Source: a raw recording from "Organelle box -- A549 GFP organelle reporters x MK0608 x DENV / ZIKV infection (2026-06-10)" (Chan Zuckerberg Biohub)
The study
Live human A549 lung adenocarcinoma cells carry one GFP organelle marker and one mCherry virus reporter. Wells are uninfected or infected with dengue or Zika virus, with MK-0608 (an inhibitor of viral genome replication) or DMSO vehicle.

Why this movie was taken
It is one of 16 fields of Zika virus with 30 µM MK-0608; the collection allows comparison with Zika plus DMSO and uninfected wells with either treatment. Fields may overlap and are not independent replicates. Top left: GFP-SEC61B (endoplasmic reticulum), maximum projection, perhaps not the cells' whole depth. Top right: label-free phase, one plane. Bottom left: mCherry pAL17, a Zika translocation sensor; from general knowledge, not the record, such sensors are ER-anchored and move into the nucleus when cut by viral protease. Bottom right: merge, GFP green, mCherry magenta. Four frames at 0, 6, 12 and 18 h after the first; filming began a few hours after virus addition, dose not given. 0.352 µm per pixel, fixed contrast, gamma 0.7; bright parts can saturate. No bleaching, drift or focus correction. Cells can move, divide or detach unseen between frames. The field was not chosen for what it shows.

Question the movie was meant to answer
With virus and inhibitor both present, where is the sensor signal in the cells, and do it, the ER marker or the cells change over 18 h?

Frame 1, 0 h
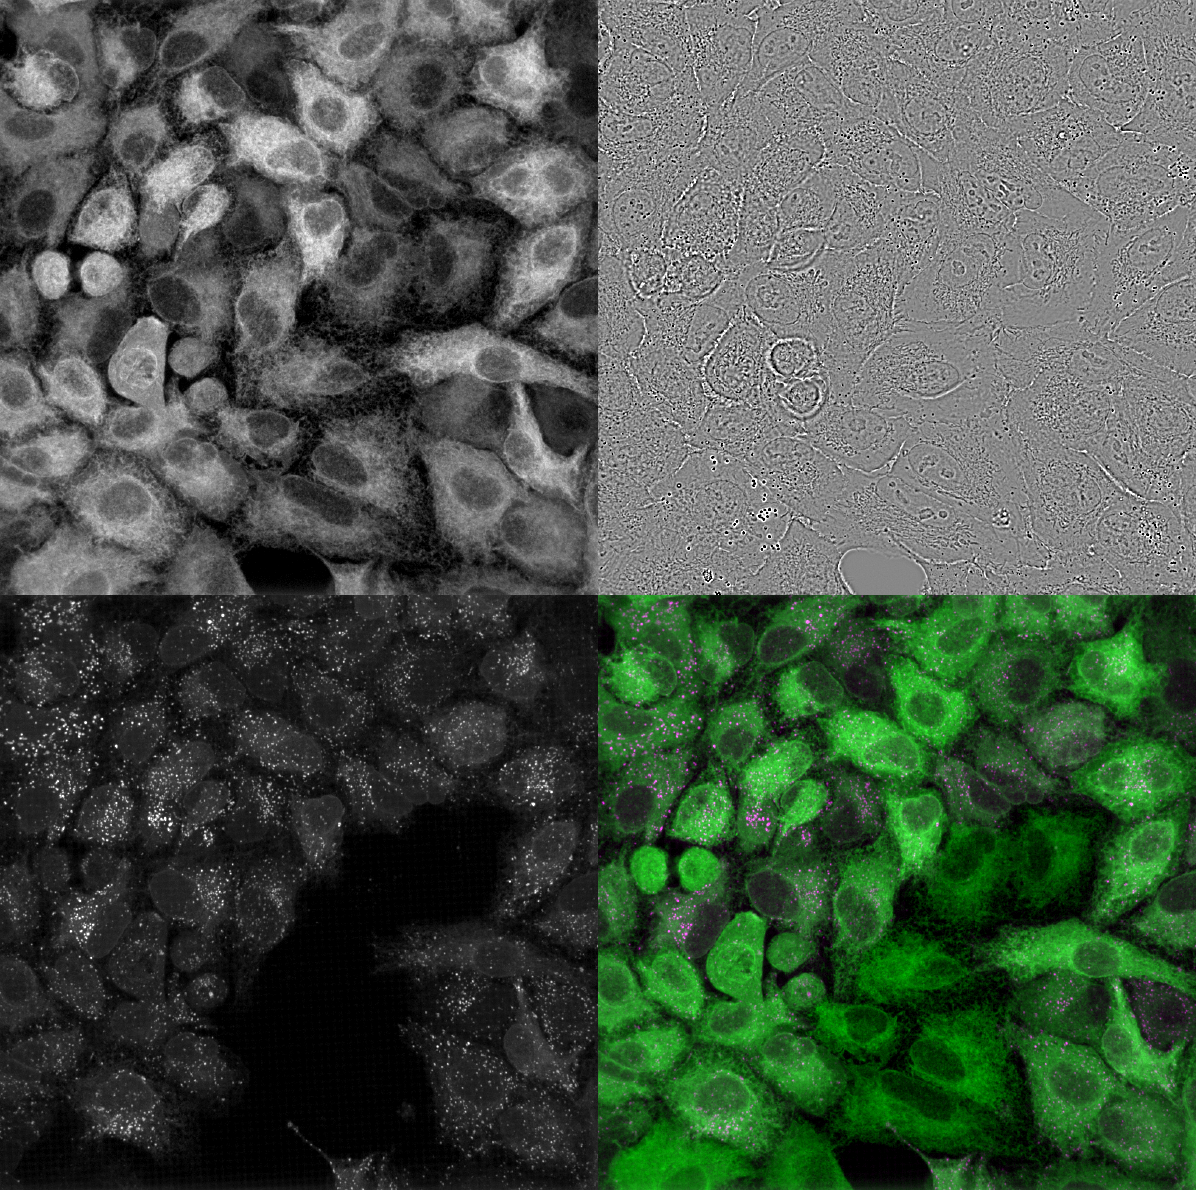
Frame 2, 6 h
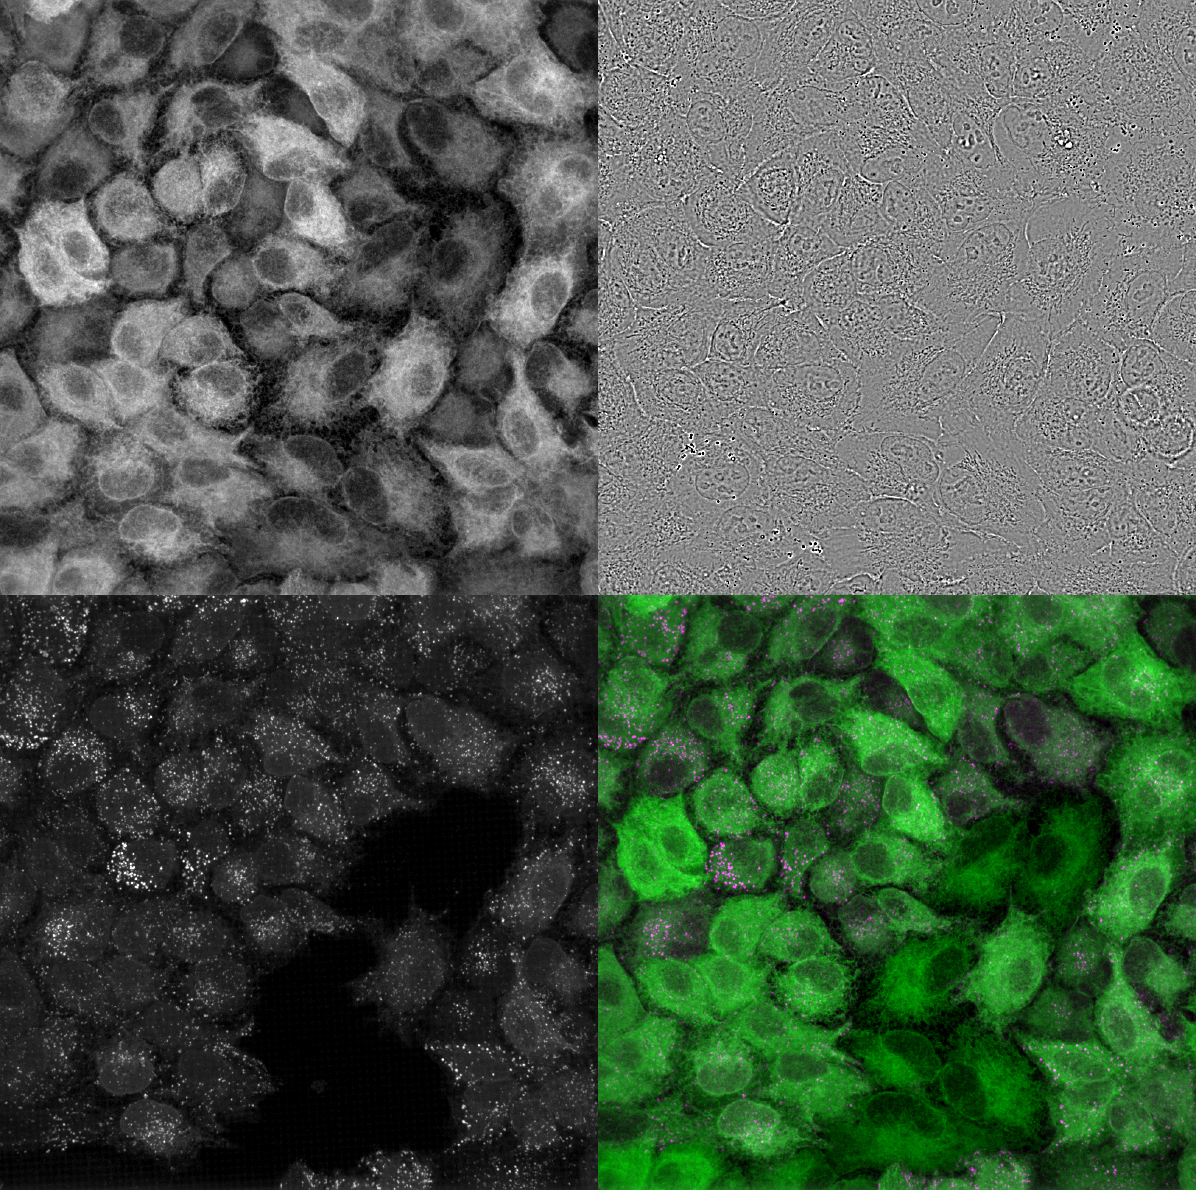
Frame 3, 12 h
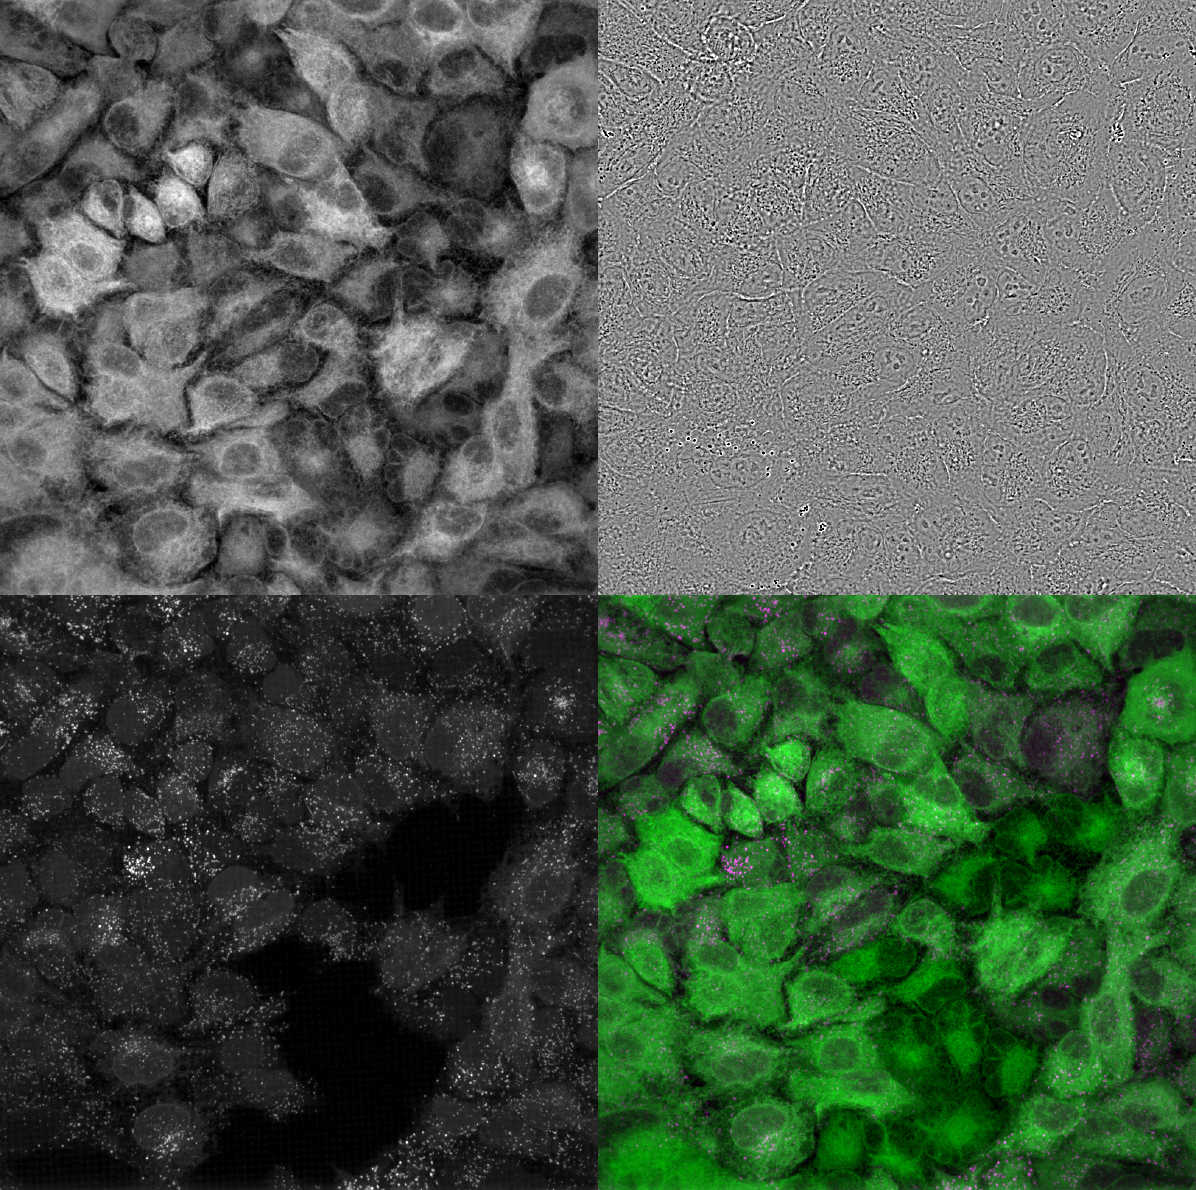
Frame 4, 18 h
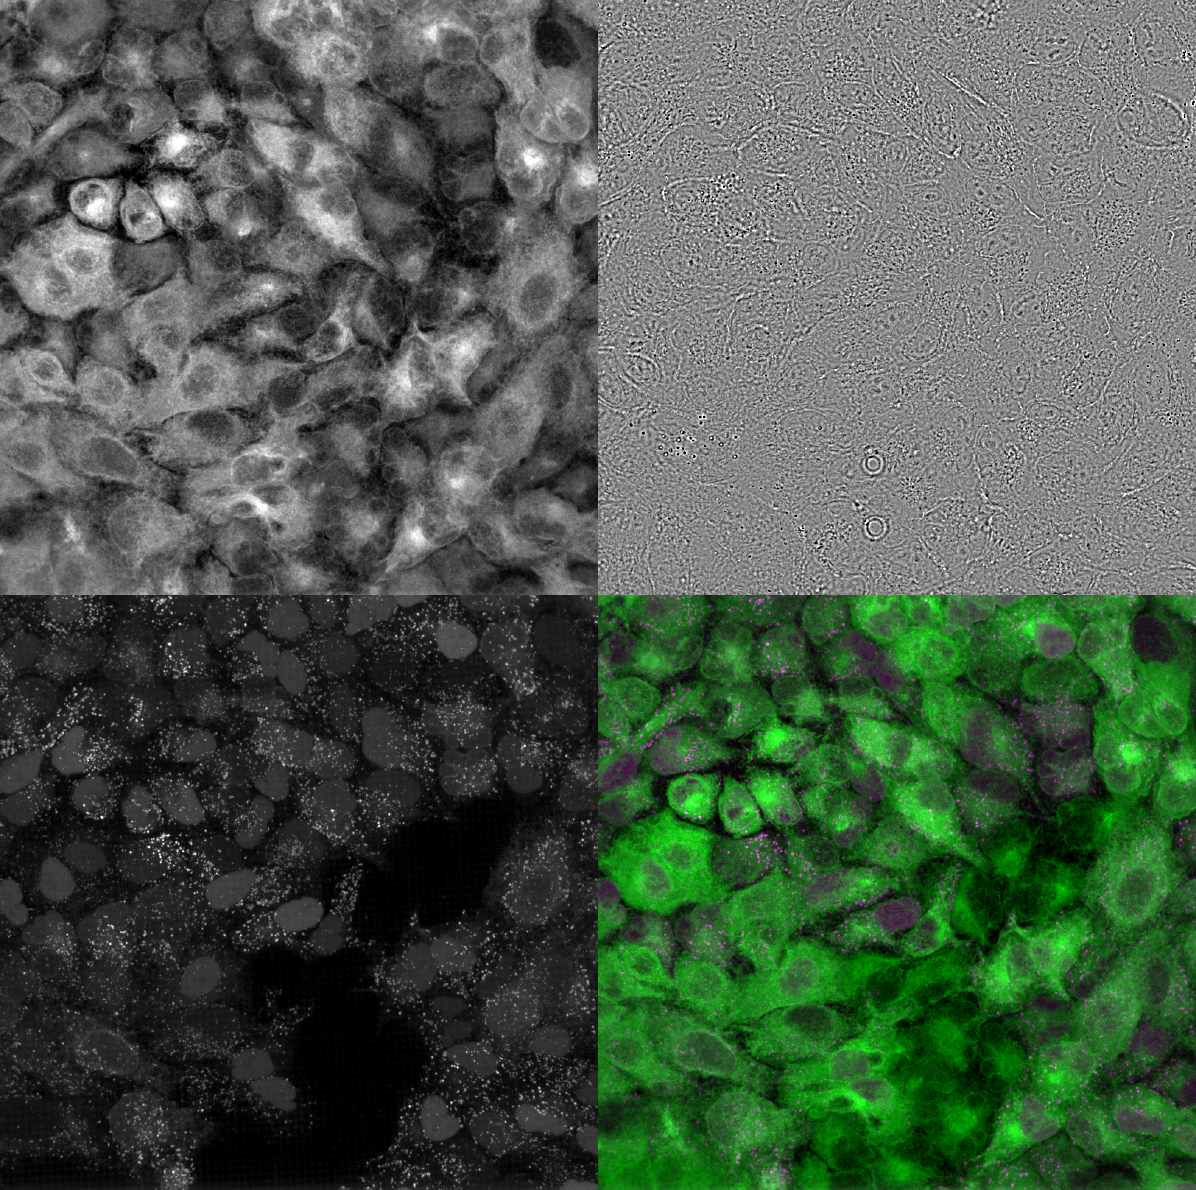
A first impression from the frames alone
Sensor-negative cells remodel their ER before most sensor-expressing neighbours. At 12 h several sensor-negative cells hold a compact SEC61B patch with small nuclear lobes wrapped around it; patches become common in expressers only at 18 h. Zika gathers ER beside the nucleus (established), so these cells are probably infected. Inference for the lead: an abundant ER-anchored sensor could act as a decoy substrate and slow polyprotein processing, or this lineage could take up more virus or phosphorylate less MK-0608 to its active form. If the decoy idea holds, the reporter delays what it measures. One lineage in one field cannot separate these, and faulty division could also lobe nuclei.

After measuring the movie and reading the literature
Sensor-free cells reshaped first in one field
In one field of Zika-infected, drug-treated human cells, a group without visible infection sensor gathered its internal membranes at 12 h before most neighbours (8 of 12 sampled positions against 1 of 36), but four other Zika fields together showed no such difference (8 of 36 against 5 of 32).

Zika virus gathers endoplasmic reticulum into a dense body beside the nucleus, where it replicates (PMC10754076). In this drug-treated field a contiguous group of cells without visible sensor shows this first.

What cannot be tested here comes first. No viral protein or RNA was stained, so infection of these cells is inferred. The mixed-culture test of the decoy idea cannot be run. Cells were not tracked across 6 h gaps.

The observation holds at 12 h. In GFP-only crops with labels hidden, a compact patch was present at 8 of 12 sensor-negative and 1 of 36 expresser positions, and lobed nuclei at 7 of 12 and 1 of 36; a smaller set gave 4 of 10 and 0 of 8. Positions are not independent cells and the blinding was partial. An area measure agrees, 1.84% against 0.44%, and was equal at 6 h, 0.22% against 0.21%. By 18 h it is 1.83% against 1.48%, but 1.83% against 0.76% after matching for SEC61B brightness, so the neighbours may not fully catch up.

The wider claim fails. In the four other Zika fields together, patches were at 8 of 36 negative and 5 of 32 expresser positions. D4_13 and C4_0 lean toward the negatives at 12 h; D4_9 shows none; C4_3 is reversed (0 of 10 against 4 of 8). C4_0 negatives are lower at 0 and 6 h, when a lead should show, while D4_13 negatives are higher at both times, possibly background. Sensor-rich expresser areas usually have more patches, not fewer, except in D4_13 at 12 h.

Infection is a fair inference: the one uninfected field measured, with drug, has no patches in sensor-negative cells, and expressers with the same form elsewhere carry nuclear sensor.

Could the data handling produce it? The SEC61B panel is a maximum projection, so thick or overlapping cells could look like patches or lobes, though in both classes. The mCherry panel is cut at a black point, so sensor-negative means below display and low expression is possible. Gamma was reversed before measuring, and saturation was at most 0.1% of GFP pixels. Frames 6 h apart only bracket onset.

The likeliest account is that this group was reached earlier or was more permissive, with sensor loss incidental. Failed division may add to the lobes. ER gathering and cleavable sensors are published; I found no report of sensor-free cells leading. What is left as new is one local difference in one field, cause unknown.

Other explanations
1. Sensor is a decoy substrate that slows infection (about 7%). The needed test, mixed sensor, uncleavable-sensor and parental cells at one dose, cannot be run here. For: main movie; 2 of 4 other Zika fields lean this way; in D4_13 at 12 h the sensor-richest third of expresser area has fewest patches (1.04/1.30/0.39% by rising tercile). Against: C4_3 reversed, D4_9 none, C4_0 negatives lower at 0 and 6 h; richer areas have more patches in the main movie at 12 h (0.20/0.26/0.84) and in DMSO (C4_0 0.55/4.15/4.53, C4_3 1.96/3.96/6.29). The gradient is confounded by sensor moving to nuclei.
2. The group takes up more virus, is more permissive, or activates less MK-0608 (about 15%, part of a lineage effect). Untestable here.
3. Faulty division lobes the nuclei and ER fills the middle (about 13%). For: rounded separate lobes, a very large nucleus in the patch at 0-6 h. Against: similar lobes in sensor-cleaving Zika cells; an occasional lobed nucleus but no patches in the uninfected drug field. May coexist with infection.
4. Projection, crowding or selection artefact (about 10%). The maximum projection can turn a thick or overlapping region into a bright patch and make overlapping nuclei look lobed; no z-stack was available to check. It applies to both classes, and the separate lobe outlines make it a weak account of all the cells.

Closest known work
Nearest: PMC10754076 (opened in passages): Zika gathers ER into large perinuclear replication compartments with NS proteins and dsRNA, rising from 16 h post infection, imaged live. Same patch; no comparison of sensor-negative with expressing cells, no inhibitor. Left as new: only the local 12 h difference by sensor status in one field.
PMC9640912 (opened in passages): ER-anchored protease-cleaved reporter moving to the nucleus, with an ER marker, in dengue infection. Same kind of sensor; passages read do not test whether it slows infection.
PMC13288479 (opened in passages): Zika replication vesicles gather on one side of the nucleus at the MTOC in A549. Same cell line; no reporter-negative comparison in the passages read.
PMC8699624 (opened in passages): Zika viroplasm organised with microtubules and centrosome; no reporter comparison in the passages read.
Abstracts only: PMC7708840 (Zika central ER matrices); PMC5303270 (Zika extra centriolar foci and spindle mispositioning) and PMC5180086 (mitotic abnormalities in neural progenitors), a check. A search for decoy effects found nothing on this.

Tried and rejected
A first blob count was rejected because it gave as many peaks at 0 h and in uninfected cells as in infected ones; replaced by the area measure with shifted-mask null. SEC61B dimness did not explain the 12 h difference. A local infection focus fits D4_13 at 12 h but not the main movie. The sensor gradient among expressers gave mixed results: against the decoy idea in most fields, for it in D4_13 at 12 h. Not run: blind scoring at 6 and 18 h, single-cell tracking (6 h gaps), the other 12 drug fields, uninfected DMSO.

